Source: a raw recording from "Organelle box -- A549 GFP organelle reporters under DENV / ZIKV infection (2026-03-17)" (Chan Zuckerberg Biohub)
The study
Live A549 human lung adenocarcinoma cells, each well carrying one GFP-tagged organelle marker (NPM1, H2BC21, ACTB, SLC3A2 or G3BP1), were imaged in 3D every 6 h on an Andor Dragonfly spinning-disk confocal under four conditions: two uninfected replicate wells, Dengue virus and Zika virus.

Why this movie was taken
It is one of 18 uninfected control fields for the ACTB marker (wells A3 and B3; this one is B3), for comparison with Dengue (C3) and Zika (D3) fields at the same fixed contrast. Left panel: GFP-tagged ACTB, marking the actin cytoskeleton. Right panel: label-free phase of the same field, one plane, reconstructed from brightfield. Scale 0.353 µm per pixel. There are only 5 frames, at 0, 6, 12, 18 and 24 h after the first; filming began a few hours after virus was added to the infected wells. No virus was added here. GFP is a maximum projection that may not span the whole cell depth, reduced in size and shown at gamma 0.7; the brightest parts can saturate. Bleaching, drift and focus are uncorrected. Cells can move, divide or detach unseen between frames. Fields of one well may overlap and are not independent replicates. The field was not chosen for what it shows and may be uneventful.

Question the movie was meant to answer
Without virus, what do cell number, shape, arrangement and GFP-actin signal do over 24 h, as a baseline for the infected wells?

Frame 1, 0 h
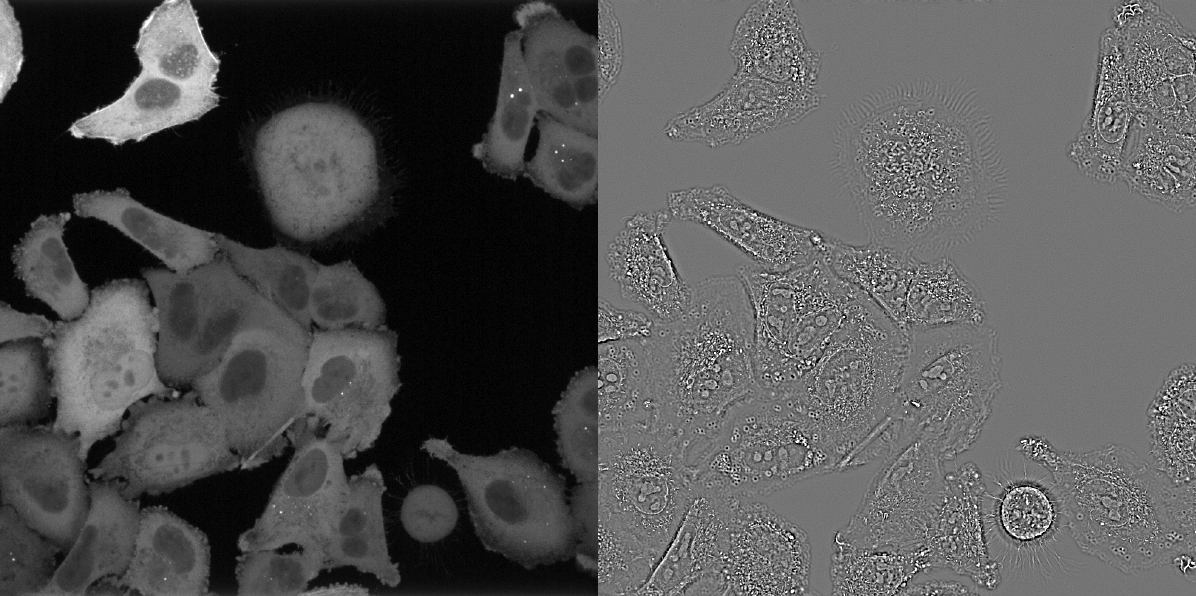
These are A549 cells, lung-derived epithelial cancer cells whose GFP-tagged beta-actin reports both soluble monomers and filaments. Actin normally cycles between these pools: assembly at the cell margin pushes out ruffles and filopodia, while myosin-pulled cortex and bundles hold shape, grip neighbours and round the cell up for division. Dengue and Zika may disturb this machinery, so this virus-free well records what growth, migration and division do to it alone over 24 h.

The culture is subconfluent, with a loose island of spread, polygonal cells in contact and open substrate around it. Most GFP-actin is diffuse in the cytoplasm and weaker in most nuclei, with enrichment at knobbly or spiky free edges and few distinct stress fibres; the projection probably blurs thin filaments into the monomer haze. Brightness differs severalfold between neighbours, most likely because cells express different amounts of tagged actin, though thickness contributes. The bright pair of nuclei above the island sits in what may be two daughters or one binucleate cell.

Two isolated cells have drawn in and are fringed by radial fibres, probably retraction fibres left anchored as the edge withdrew. The small one, about 19 µm across, is fully rounded, and a narrow band excluding GFP-actin crosses its middle as a metaphase plate would, so it is very probably in mitosis. The very large one, about 45 µm across, is flatter and shows coarse thread-like bodies at its centre but no clear nuclear outline. It is probably entering mitosis and may be polyploid, though detachment or early death remains possible.

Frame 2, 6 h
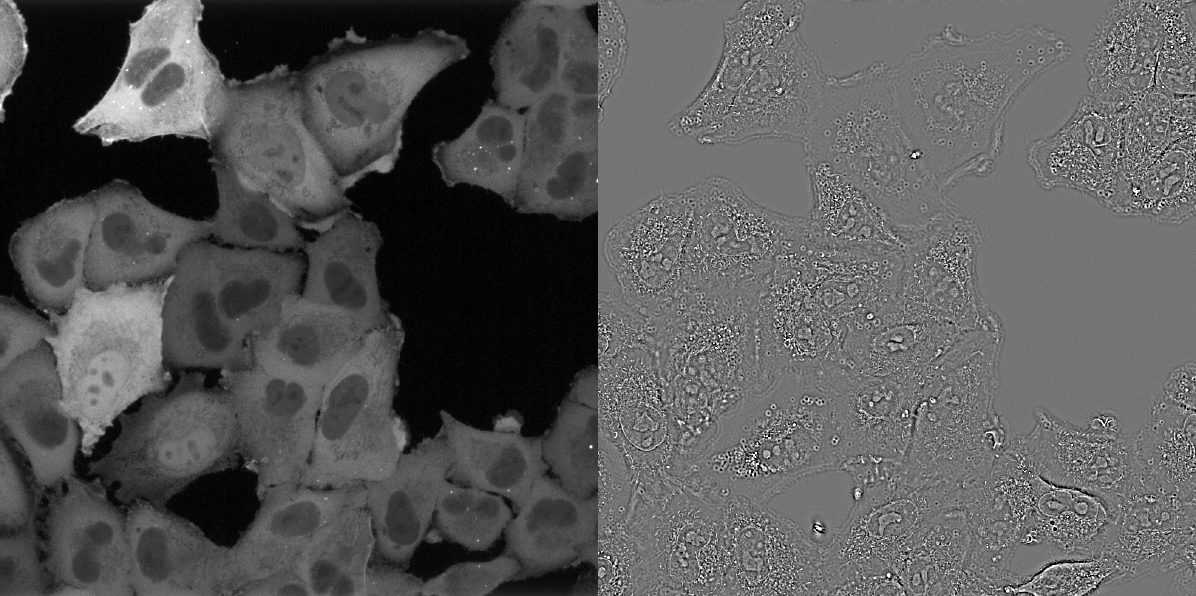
The culture has mainly been dividing and respreading. The very large cell with the fibre fringe is gone, and two flat cells of similar GFP-actin brightness lie side by side near its place, each with a large nucleus and visible nucleoli. It was therefore very probably in mitosis, which weakens the earlier detachment or death reading; the daughters' size still fits polyploidy. Cytokinesis itself fell between frames. As their mitotic cortex relaxed, the daughters probably rebuilt adhesions and pushed out Arp2/3-driven lamellipodia, consistent with the actin-rich ruffles at their free edges. They now bridge the bright cell and the island.

The small metaphase-like cell has also given way to spread, close-packed small cells. It very probably divided, but neighbours moved too much to assign daughters. The bright cell still holds two nuclei with no border between them, favouring binucleation. Island cells have shifted and reshaped, leaving a gap below while filling others, so migration as well as division is reorganising the sheet.

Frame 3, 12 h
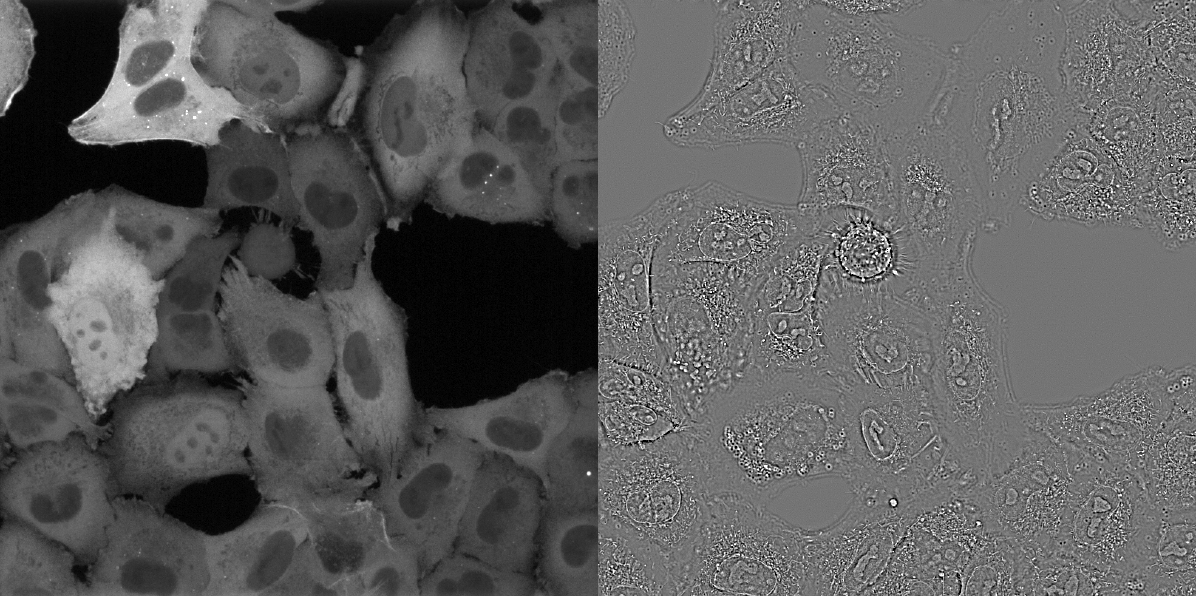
The sheet is closing its gaps by migration while another cell appears to enter mitosis. Inside the island, a dim cell has rounded up, with high phase contrast and no dark nucleus in the GFP-actin signal, as expected once the nuclear envelope breaks down. Thin actin-containing fibres still tie it to the substrate around it; such retraction fibres anchor mitotic cells and guide respreading in other epithelial cells [PMC7614879]. Beside it, two small dim cells meet along a straight, phase-bright border. They and the rounded cell now lie where two dim nuclei shared one outline at 6 h, so one of that pair may already have divided while its neighbour rounds up. This parentage is a guess, and early death of the rounded cell is not fully excluded.

The two large daughters have moved apart: one stays beside the bright cell, while the other has joined the right-hand cluster, and dim island cells have advanced between them. Island and cluster are now linked. Cells near the rounded one show comb-like edges, and one has elongated with lengthwise fibres, suggesting contractile tension as neighbours pull and rearrange. The bright cell keeps both nuclei, strengthening the binucleate reading; the actin line along its concave free edge is probably a contractile bundle.

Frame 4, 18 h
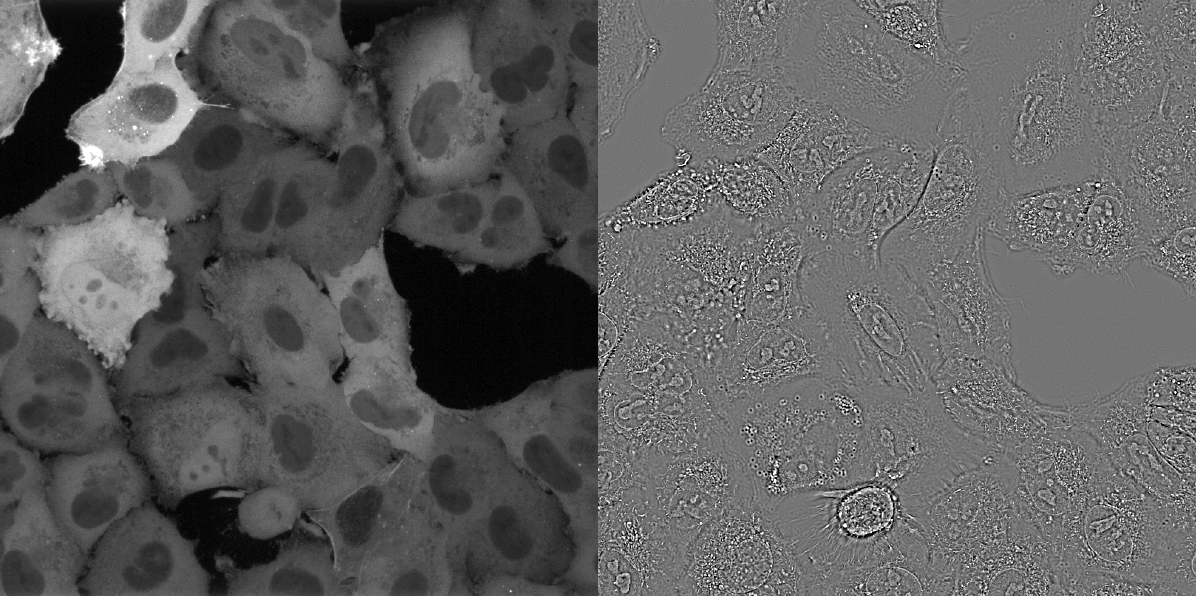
Division is adding cells while migration packs them closer. Where the rounded cell was tethered, two dim, flat cells with closely apposed nuclei now fill the space, and both flanking cells can still be accounted for. These are very probably its daughters, which supports mitosis over death. The elongated fibre-lined cell has been replaced by two cells end to end, each about as bright as it was, so it probably divided too and shared its GFP-actin between daughters, its fibres perhaps dismantled for rounding. A new rounded cell with retraction fibres and no normal nucleus at the lower gap is probably in mitosis; small GFP-excluded patches lined up inside it may be condensed chromosomes.

Two small cells, possibly sisters, have closed the gap beneath the bright cell, whose concave actin line is gone as that edge meets neighbours. An actin-dense knob at its corner may be a ruffle or retracting protrusion. Its two nuclei have separated widely across a narrower waist, weakening my binucleate reading: these may be two daughters. The right-hand gap persists but is about a quarter smaller.

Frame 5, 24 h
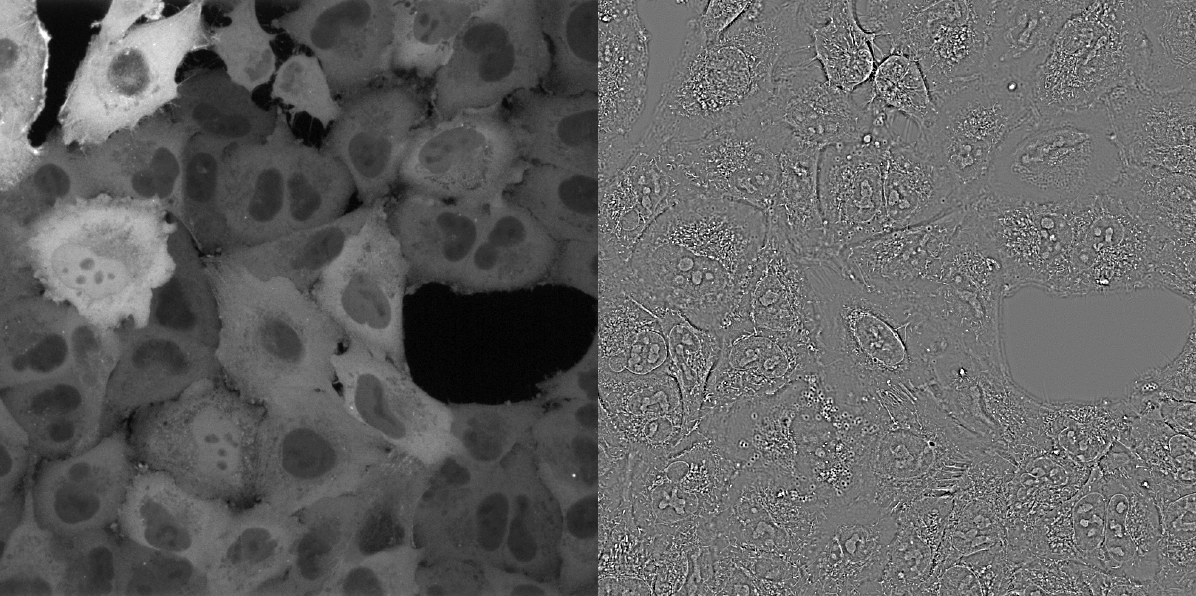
The sheet is nearing confluence as divisions finish and neighbours spread into open substrate. Where the rounded cell sat in the lower gap, two similarly labelled flat cells now fill the space, very probably its daughters, supporting mitosis. Near the top, two small, equally labelled cells replace the broad flat daughter of the giant cell that lay beside the bright cell. They keep its brightness and its unusually weak contrast between nucleus and cytoplasm, and fine fibres span newly bare substrate beside them. It therefore probably rounded, divided and began respreading between frames, which would be this lineage's second division within 24 h. The other large daughter is no longer recognisable as one broad cell: a smaller cell with a similar pale nucleus lies close to its place and another sits at the upper edge, so it has either compacted or also divided.

The bright cell's upper nucleus is no longer beside the lower, which lies in a single-nucleus cell, further favouring two daughters over binucleation. Its dense actin knob has given way to a spiky spread edge, as expected of transient assembly. The right-hand gap has narrowed, mainly as the cells above advance. Actin fibres now converge where several cells meet, suggesting shared tension.

Cell-to-cell GFP-actin differences persist; one bright cell keeps nuclear signal comparable to its cytoplasm, excluding nucleoli. Unequal expression, nuclear GFP, ruffling and rounding therefore belong to the baseline and cannot alone indicate infection.

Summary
These A549 cells reuse one actin pool for spreading, migration and division, and over 24 h they turned a loose island into a nearly confluent sheet. At 0 h two drawn-in cells, tethered by probable retraction fibres, stood apart from spread neighbours; the small one carried a metaphase-like band that excluded GFP-actin. By 6 h the very large one had been replaced by two big, similarly labelled cells, very probably daughters, with ruffled edges. The same sequence recurred from a rounded cell at 12 h to a flat pair at 18 h, and from another at 18 h to a pair at 24 h. One big daughter of the giant cell was itself replaced by two small cells by 24 h, so this lineage probably divided twice. No cleavage was caught, so each division is inferred. The daughters probably dismantled the mitotic cortex and respread by Arp2/3-driven protrusion, while neighbours advanced into gaps. By 12 h the island and right-hand cluster were linked; by 18 h the gap beneath the bright cell had closed, and by 24 h the right-hand gap was little more than half its 12 h size. I saw no clear cell death.

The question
Without virus, cell number rises, from roughly 30 visible nuclei to roughly 50, though immigration across the field edges contributes and lobed nuclei make the count approximate. Cells cover about 59% of the field at 0 h and 94% at 24 h, changing from spread shapes with free edges to a packed, polygonal sheet, with brief rounding for division (rounded or drawn-in cells at 0, 12 and 18 h; probable daughters at 6, 18 and 24 h). GFP-actin stays mostly diffuse, with transient edge ruffles and few bundles. Brightness differs widely between cells, but the typical displayed brightness of cell-covered area stays within a few per cent throughout. Two other uninfected fields, one from each well, also filled in (61 to 93% and 44 to 87%) with similarly steady signal. The movie answers arrangement and shape clearly, but number and signal only partly: it is one field, sampled every 6 h, with some saturation and uncorrected bleaching. It cannot by itself show what infection changes.

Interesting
1. Two cells, one bright and one dimmer with many phase-visible vesicles, keep high nuclear GFP from 0 to 24 h without visibly dividing: roughly 0.8 to 1.6 times nearby cytoplasm, against under half in typical neighbours. A bright cell with a similarly pale nucleus also appears in the other uninfected well. This could mean altered nuclear actin transport, free GFP, or cell-cycle arrest. I am fairly sure of the signal and unsure of the cause. Optical sections, a GFP immunoblot, a nuclear-actin probe and EdU would separate these.

2. The bright pair of nuclei shared a seemingly continuous cytoplasm through 12 h, then separated. Abscission may have been delayed, or a hidden border may have existed throughout. Confidence is low to moderate; a membrane marker, midbody marker and 10-min imaging would decide.

3. The giant cell's second large daughter was broad, with an indented nucleus, at 18 h. At 24 h a more compact cell with a smoother, smaller-looking pale nucleus lies near its place, and another pale-nucleus cell has appeared at the upper edge. Either it compacted as neighbours crowded in, or it divided like its sister and these are the two products. Confidence is low either way; DNA-content and lamin imaging with 10-min tracking would decide.

